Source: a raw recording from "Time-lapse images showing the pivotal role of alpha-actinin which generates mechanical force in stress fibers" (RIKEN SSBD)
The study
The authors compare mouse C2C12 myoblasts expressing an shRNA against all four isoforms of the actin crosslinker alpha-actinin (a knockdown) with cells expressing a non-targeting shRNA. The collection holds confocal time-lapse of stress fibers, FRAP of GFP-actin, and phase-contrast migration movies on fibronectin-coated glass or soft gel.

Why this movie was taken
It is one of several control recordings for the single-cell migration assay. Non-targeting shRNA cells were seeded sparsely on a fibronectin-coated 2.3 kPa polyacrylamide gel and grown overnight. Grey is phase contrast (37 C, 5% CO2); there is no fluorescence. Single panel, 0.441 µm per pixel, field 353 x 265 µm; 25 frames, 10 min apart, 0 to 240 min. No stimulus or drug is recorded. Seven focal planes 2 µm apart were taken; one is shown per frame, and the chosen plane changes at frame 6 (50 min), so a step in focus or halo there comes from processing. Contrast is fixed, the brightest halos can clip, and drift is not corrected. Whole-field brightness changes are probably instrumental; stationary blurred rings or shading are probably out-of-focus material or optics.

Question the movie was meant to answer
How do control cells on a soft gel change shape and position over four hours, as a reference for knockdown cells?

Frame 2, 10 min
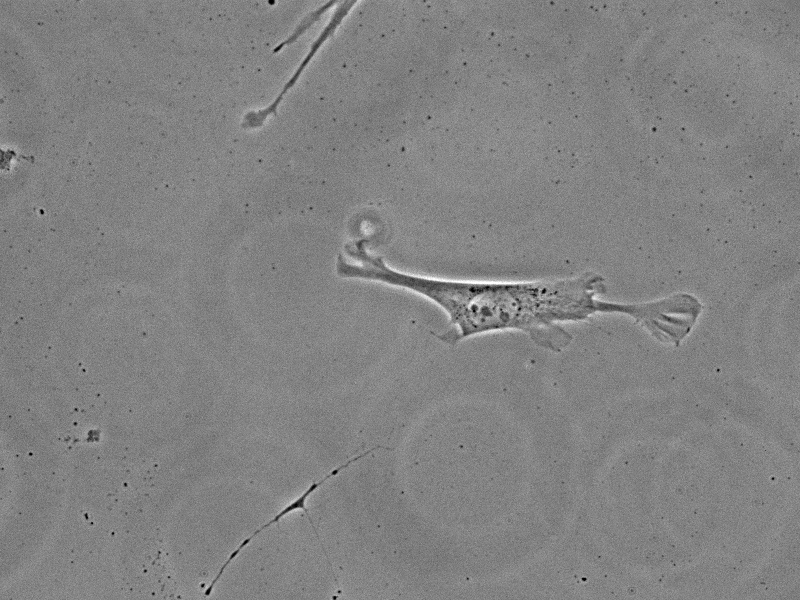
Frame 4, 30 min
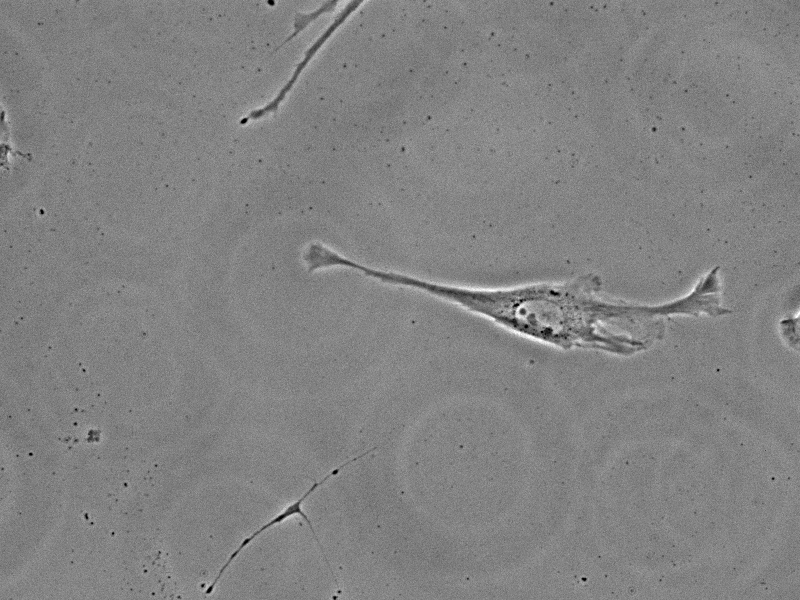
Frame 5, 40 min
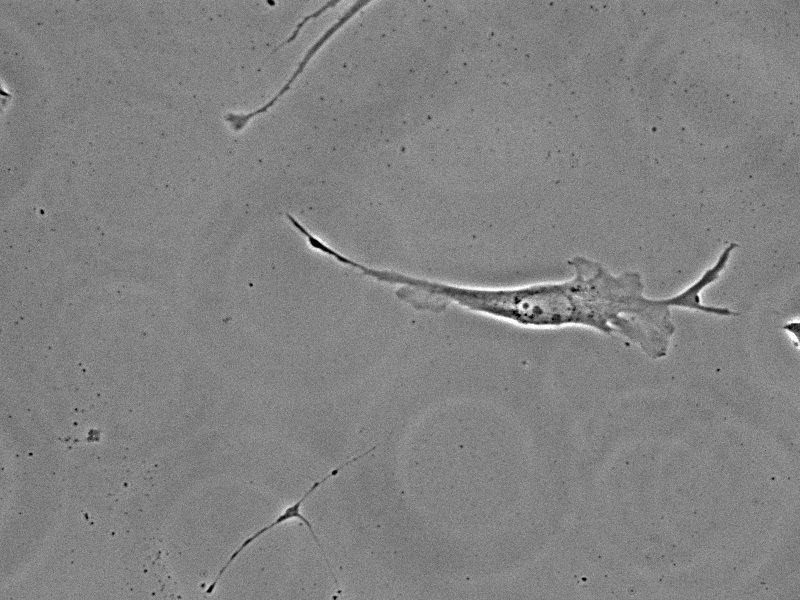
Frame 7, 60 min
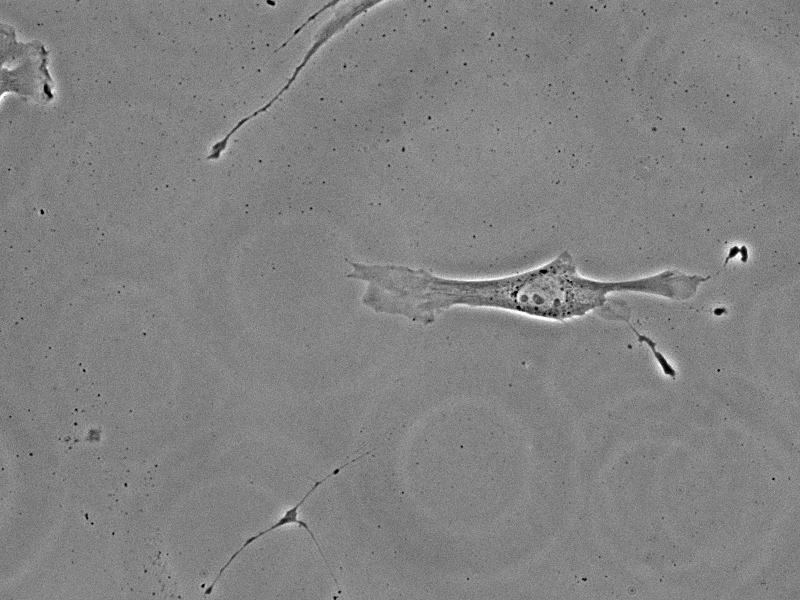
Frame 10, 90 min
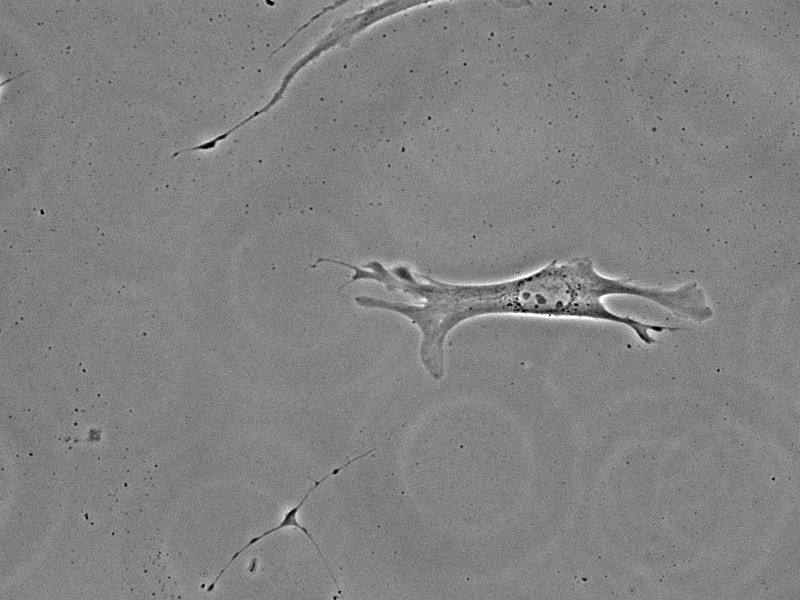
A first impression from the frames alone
Nearly severed front tips compact while tethered, then disappear as new processes reach their sites. Seen: the fork at 40 min becomes two dense fragments at 50 min. Fine, partly beaded lines lead from them toward the cell. The upper fragment shortens from a hook to a small clump by 60 min and the lower one becomes a rounded bead by 70 min. Each is gone once a process arrives (70-80 min). Inference: the fragments keep their own contractile cortex or are shaped by surface tension, and the tether guides or drives recapture. Recapture is not proven, because a fragment could float away between frames. A process that is almost shed and then reclaimed is an unusual alternative to either clean retraction or permanent loss.

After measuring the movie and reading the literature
Nearly shed cell tips often get taken back
In one mouse muscle precursor cell on a soft gel, five pieces of the cell edge were left almost cut off on thin threads, and four of the five were gone once a new extension of the same cell had come up to them, which suggests but does not prove that the cell took them back.

What could not be tested comes first. Phase contrast every ten minutes cannot show whether these pieces share cytoplasm with the cell, and no strand was cut. Only one plane of seven is shown per frame: no projection or averaging is described, but a piece lifting out of that plane could look lost. The plane also changes at 50 min, when the first islands appear. That could alter strand visibility, but not the gross shedding, which also occurs in single-plane movie 0207_6, nor the changes after 50 min.

A crawling myoblast must peel its extensions off the gel, and here peeling was often incomplete. At 40 min the right-hand front was a dense fork; at 50 min both prongs were dark islands with faint strands. The upper fell from about 41 to 28 um2 in ten minutes, the lower from 14.2 to 8.8 um2 in twenty. Drift was at most 0.3 px. The first reader's observation is confirmed.

Five such fragments were followed in this cell. Four of five were gone when, or one frame after, a process came up to them. The clearest, a bead, sat uncontacted for six frames, crept toward the cell, touched a lamella at 180 min and was gone at 190 min. In contrast, three of three uncontacted pieces with no visible strand, in control 0207_6 and knockdown 0207_5, stayed put, one for 170 min. Re-incorporation is therefore the best inference, about 65%.

Evidence against is real. The fifth fragment vanished with the nearest edge about 10 um away, and a tethered knob in the knockdown vanished with no process arriving. Processes reached only the near edge of the upper island and stopped just short of the lower, so covering is not shown for these. One fragment did not compact. A dark speck faded with no cell on it. Haul-in along the strand may explain as much as regrowth.

Cause is untested. Shrinkage continued in 0207_6 with no visible strand, so pulling need not drive it, but cortex, recoil and surface tension are indistinguishable. Guidance is confounded with the cell's habit of re-extending along its own axis.

The probable source paper could not be read. The nearest paper opened, PMC9950420, reports retraction-fibre swellings that shrink back. What remains is a description in one cell of larger, preformed tips nearly severed and usually gone when the edge returns: a new case of a known kind. The worthwhile test is fast membrane imaging with strand cutting beside an advancing edge.

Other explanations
1. Haul-in along the strand with no need for a returning process (about 60% for C; probably contributes to B and D; fits the knockdown knob).
2. Detached and floated off, or left the shown focal plane (about 20% for most of A, B, D, E; 30% for C). For: 10 min gaps, one plane shown, empty sites at A and B, and a dark speck at (629,346) that faded with no cell on it. Against: 3 of 3 uncontacted fragments elsewhere stayed.
3. Tether guides or drives regrowth (about 20%, untested). For: at 60 min the new process tip (708,277) lies where A's strand ran. Against: the cell re-extends along the same axis anyway, and C's site was not reached.
4. Engulfment of a truly separated piece (about 10%); continuity cannot be seen.
5. Fragment re-spread in place or was covered by the arriving edge (about 15%; fits E best).
6. Focus or processing artefact for the shedding itself (under 5%). Percentages are judgements and overlap.

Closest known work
Nearest opened: PMC9950420 (passages read), where swellings on retraction fibres grow or shrink back, and tension-driven swellings can move along membrane tubes. Same: reversible beads on a strand behind a cell edge. Differs: here preformed process tips of about 9-41 um2 condense and most are gone once the same cell's edge returns. Left as new: only that description, in one cell.
PMC11473597 (passages read): migrasomes about 2 um and retractosomes 50-250 nm; detached migrasomes can be internalised by neighbours. Differs in size and in that the parent cell is involved.
PMC7842913 (passages read): failed rear retraction and fragmentation under excess contractility; no reclaiming in the passages read.
PMC4167701 (abstract in search only): filopodial adhesions under lamellipodial cycles, also on soft gels; no fragments.
PMC11347286 (passages read): stress fibre mechanics review; no fragments.
PMC9958379: not readable.

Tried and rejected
Automatic detection outside a texture mask missed D and E in many frames because strands and halos joined the mask; fixed-region thresholds were used. Integrated darkness as mass: dropped for clipping and halo. No test statistic: few events, one cell, contact partly defined by outcome. A small remnant near the upper cell's tail at 220 min, not seen at 230 min in the supplied stills, was not measured and could be a further loss without contact. Control versus knockdown frequency not compared. Ten searches found no report of reclaiming; a check returned mostly dentistry, so absence is weak evidence.

